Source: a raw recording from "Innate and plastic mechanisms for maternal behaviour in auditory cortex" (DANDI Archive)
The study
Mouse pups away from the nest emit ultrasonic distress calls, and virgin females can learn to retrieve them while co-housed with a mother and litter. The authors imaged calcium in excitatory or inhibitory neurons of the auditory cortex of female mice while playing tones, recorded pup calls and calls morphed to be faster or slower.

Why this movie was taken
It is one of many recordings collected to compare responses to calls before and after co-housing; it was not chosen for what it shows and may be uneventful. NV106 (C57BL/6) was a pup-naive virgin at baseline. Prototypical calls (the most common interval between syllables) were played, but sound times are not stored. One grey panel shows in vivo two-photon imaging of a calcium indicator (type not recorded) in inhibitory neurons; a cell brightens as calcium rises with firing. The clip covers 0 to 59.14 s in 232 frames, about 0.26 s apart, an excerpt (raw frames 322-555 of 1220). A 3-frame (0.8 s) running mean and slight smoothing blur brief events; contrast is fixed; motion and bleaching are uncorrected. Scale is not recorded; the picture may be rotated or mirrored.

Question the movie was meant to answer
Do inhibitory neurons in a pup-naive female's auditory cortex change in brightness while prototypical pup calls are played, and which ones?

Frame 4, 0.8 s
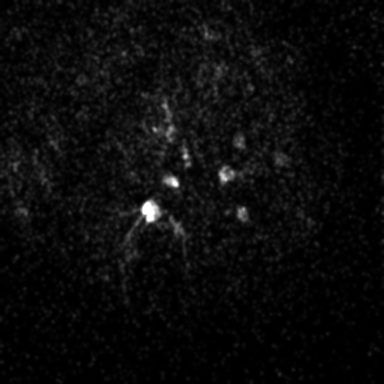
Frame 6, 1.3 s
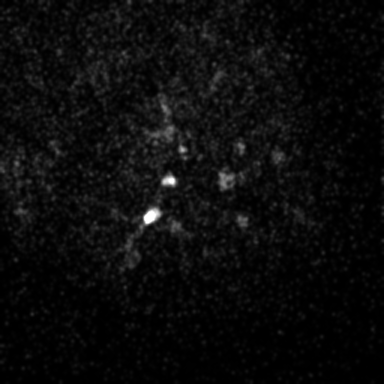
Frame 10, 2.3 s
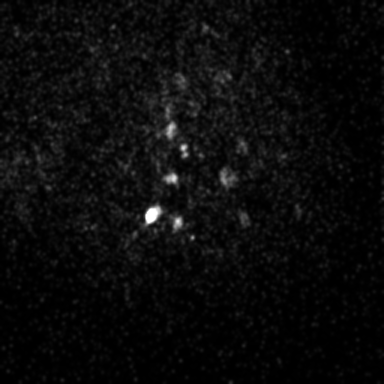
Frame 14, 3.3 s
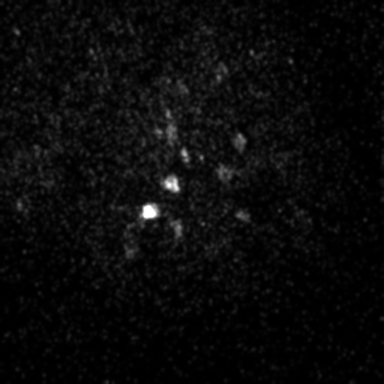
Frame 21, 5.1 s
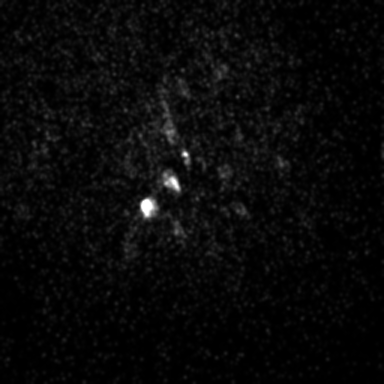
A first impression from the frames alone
The neighbour is relatively dim at each shared rise and brighter about 2-4 s later. Seen: the neighbour is a small cap at 1.3-2.3 s and brighter by 4.9 s. It is compact at 11.0 s and a larger bright crescent at 14.1 s. It is moderate at 21.0 s and bright at 24.8-25.3 s, then reduced at 32.0 s and somewhat brighter at 33.8 s. It is dim at 41.7-42.2 s and near display maximum at 44.0 s, then dimmest at 52.2 s and brighter at 54.0 s. The notes treat only the last two cycles as a possible inhibition-and-release, but the same order is suggested in all six. Established: cortical interneurons inhibit one another, and some cells give offset or rebound responses. Inference: this cell may be suppressed during the population response and active afterwards, or driven by a slow arousal signal. Its outline changes every time, so a repeated depth excursion after each sound is a strong rival. It also brightens off schedule, for example at 7.4-8.4 s.

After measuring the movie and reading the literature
One inhibitory neuron may brighten after its neighbours
In a patch of mouse auditory cortex, one inhibitory cell was brighter about three to four seconds after the others in all five complete presumed call cycles, but the effect is small, only partly repeats in other recordings of the same cell, and brain movement or chance could explain it.

The two tests that would decide this cannot be run: real call times are not stored, and there is no structural channel for depth. What follows is narrower than the first reader's claim.

Inhibitory neurons and neuropil here brighten together about every ten seconds. Folding on raw frame number gives a best period of 40 frames (10.24 s) in this movie and in two other mice, with the same phase within two frames. The other two recordings of this mouse rise at that phase too, but 40 is not their strongest period. I treat it as the call clock; that is inference.

One cell, 1 of 10 measured structures, is brighter late than early in 5 of 5 complete clocked trials, by 6-43%, and in 6 of 6 of the reader's events by 4-122 units. One event carries much of the mean, another window gives p=0.17, and 5 of 40 random phases do as well. 'Dim at each rise' fails at 11 s. The cell also peaks off schedule.

The same cell could be sought in two further recordings. After retrieval onset it is again later-bright in 5 of 5 trials (phase-randomised p=0.033, phase rank 0.175), with neuropil correlation +0.56 near 3.8 s. But this falls to 4 of 5 with in-plane motion removed and 3 of 5 with motion and shape removed, and its late windows carry a small same-signed vertical shift. In the second baseline recording 0 of 2 clean trials show it. Overall 10 of 12 clean trials are positive; pooled random-phase p is 0.034 for the two favourable movies and 0.055 for all three.

In the main movie the order survives both regressions, 5 of 5, and early and late pixel patterns are as alike as two early ones. Depth movement is weakened there, not excluded, and stronger as a rival in the repeat.

Suppression and release is not supported: there is no dependable dip below pre-call level, only a negative zero-lag correlation with neuropil. Arousal is untested. Centred averaging moves peaks by zero, and clipping only shrinks them; the excerpt limits us to five complete trials of about thirty.

The nearest work I opened, PMC9525174, describes offset-only and suppressed auditory cortical units, reported as not observed among tagged or putative interneurons. The source paper was not readable. I put a real, neural late rise at about 40%, chance 35%, movement 25%.

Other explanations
(a) Chance alignment of slow spontaneous activity with a 10.24 s cycle, about 35%. For: off-schedule peaks; random-phase ranks 0.125, 0.175 and 0.325 in the three movies; window-median ranks 0.20, 0.125, 0.20. Against: 10/10 trials in two movies, 10/12 clean over three.
(b) Call-locked brain movement or depth change, about 25%. For: outlines change between single frames; brightness-area r=0.73 in the main movie; late vertical shift is same-signed in 5/5 post-retrieval trials (-0.12 to -0.70 px) and 4/5 main trials; the post-retrieval effect shrinks to 4/5 and 3/5 after regression; shape and motion account for 76% and 54% of in-sample variance. Against: main effect survives both regressions; early-late pixel patterns correlate 0.93-0.99 against 0.94-0.97 early-early; area change is not locked (rank 0.20); cross-validated shape R2 only 0.13. Shape regressors partly contain brightness, so they may remove true signal. No structural channel exists to decide.
(c) Inhibition then release, under 10%, a sub-case of the neural reading. For: zero-lag correlation with neuropil -0.40, -0.45, -0.32 (p 0.046, 0.035, 0.076). Against: no locked dip.
(d) Slow arousal or movement drive, the other sub-case; cannot be separated because no behaviour is stored.
(e) Processing: under 5%. Centred running means of 3, 5 and 7 frames shift a peak by 0; order holds for radii 6-12 px and without neuropil subtraction, first trial about 0 at 16 px. Display clipping shrinks peaks but cannot reorder them.

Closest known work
Nearest: PMC9525174 (Olsen & Hasenstaub 2022; passages opened), awake mouse auditory cortex. Same: offset-only (245 of 2127 units) and typically inhibited (142 of 2127) cells. Differs: noise bursts, spikes, sub-second timing; it says these patterns were not observed among tagged or putative interneurons, though its clustering places each cell type in a variety of clusters. Left as new, if real: a call-cycle-locked rise seconds late in an inhibitory cell.
PMC4460767 (Mesik 2015; opened): A1 VIP cells lag PV cells by 10.6 ms and pyramidal by 7.5 ms, milliseconds not seconds, anaesthetised.
PMC6226614 (opened): layer 1 NDNF interneurons inhibit dendrites for seconds; no late call-locked cell in the passages read.
PMC5767681 (opened): sustained tone enhancement or suppression in pyramidal cells.
PMC8387235 (opened): maternal plasticity; no matching cell in the passages read.
PMC8058405, PMC6751373 (abstracts only): movement and VIP effects in auditory cortex.

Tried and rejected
Suppression then rebound: no locked dip. Spill-over from neuropil: opposite sign. Linear in-plane motion as the main cause in this movie: correlations 0.04 and 0.19, effect survives regression; not rejected for rec_15980677. Shape as full predictor: cross-validated R2 0.13. Running-mean delay: zero shift. NV33 cells (259,35), (315,157), (241,236) as the same class: phase ranks 0.07-0.12 and mixed trials without neuropil subtraction. Registration in a check failed and was redone in a check.

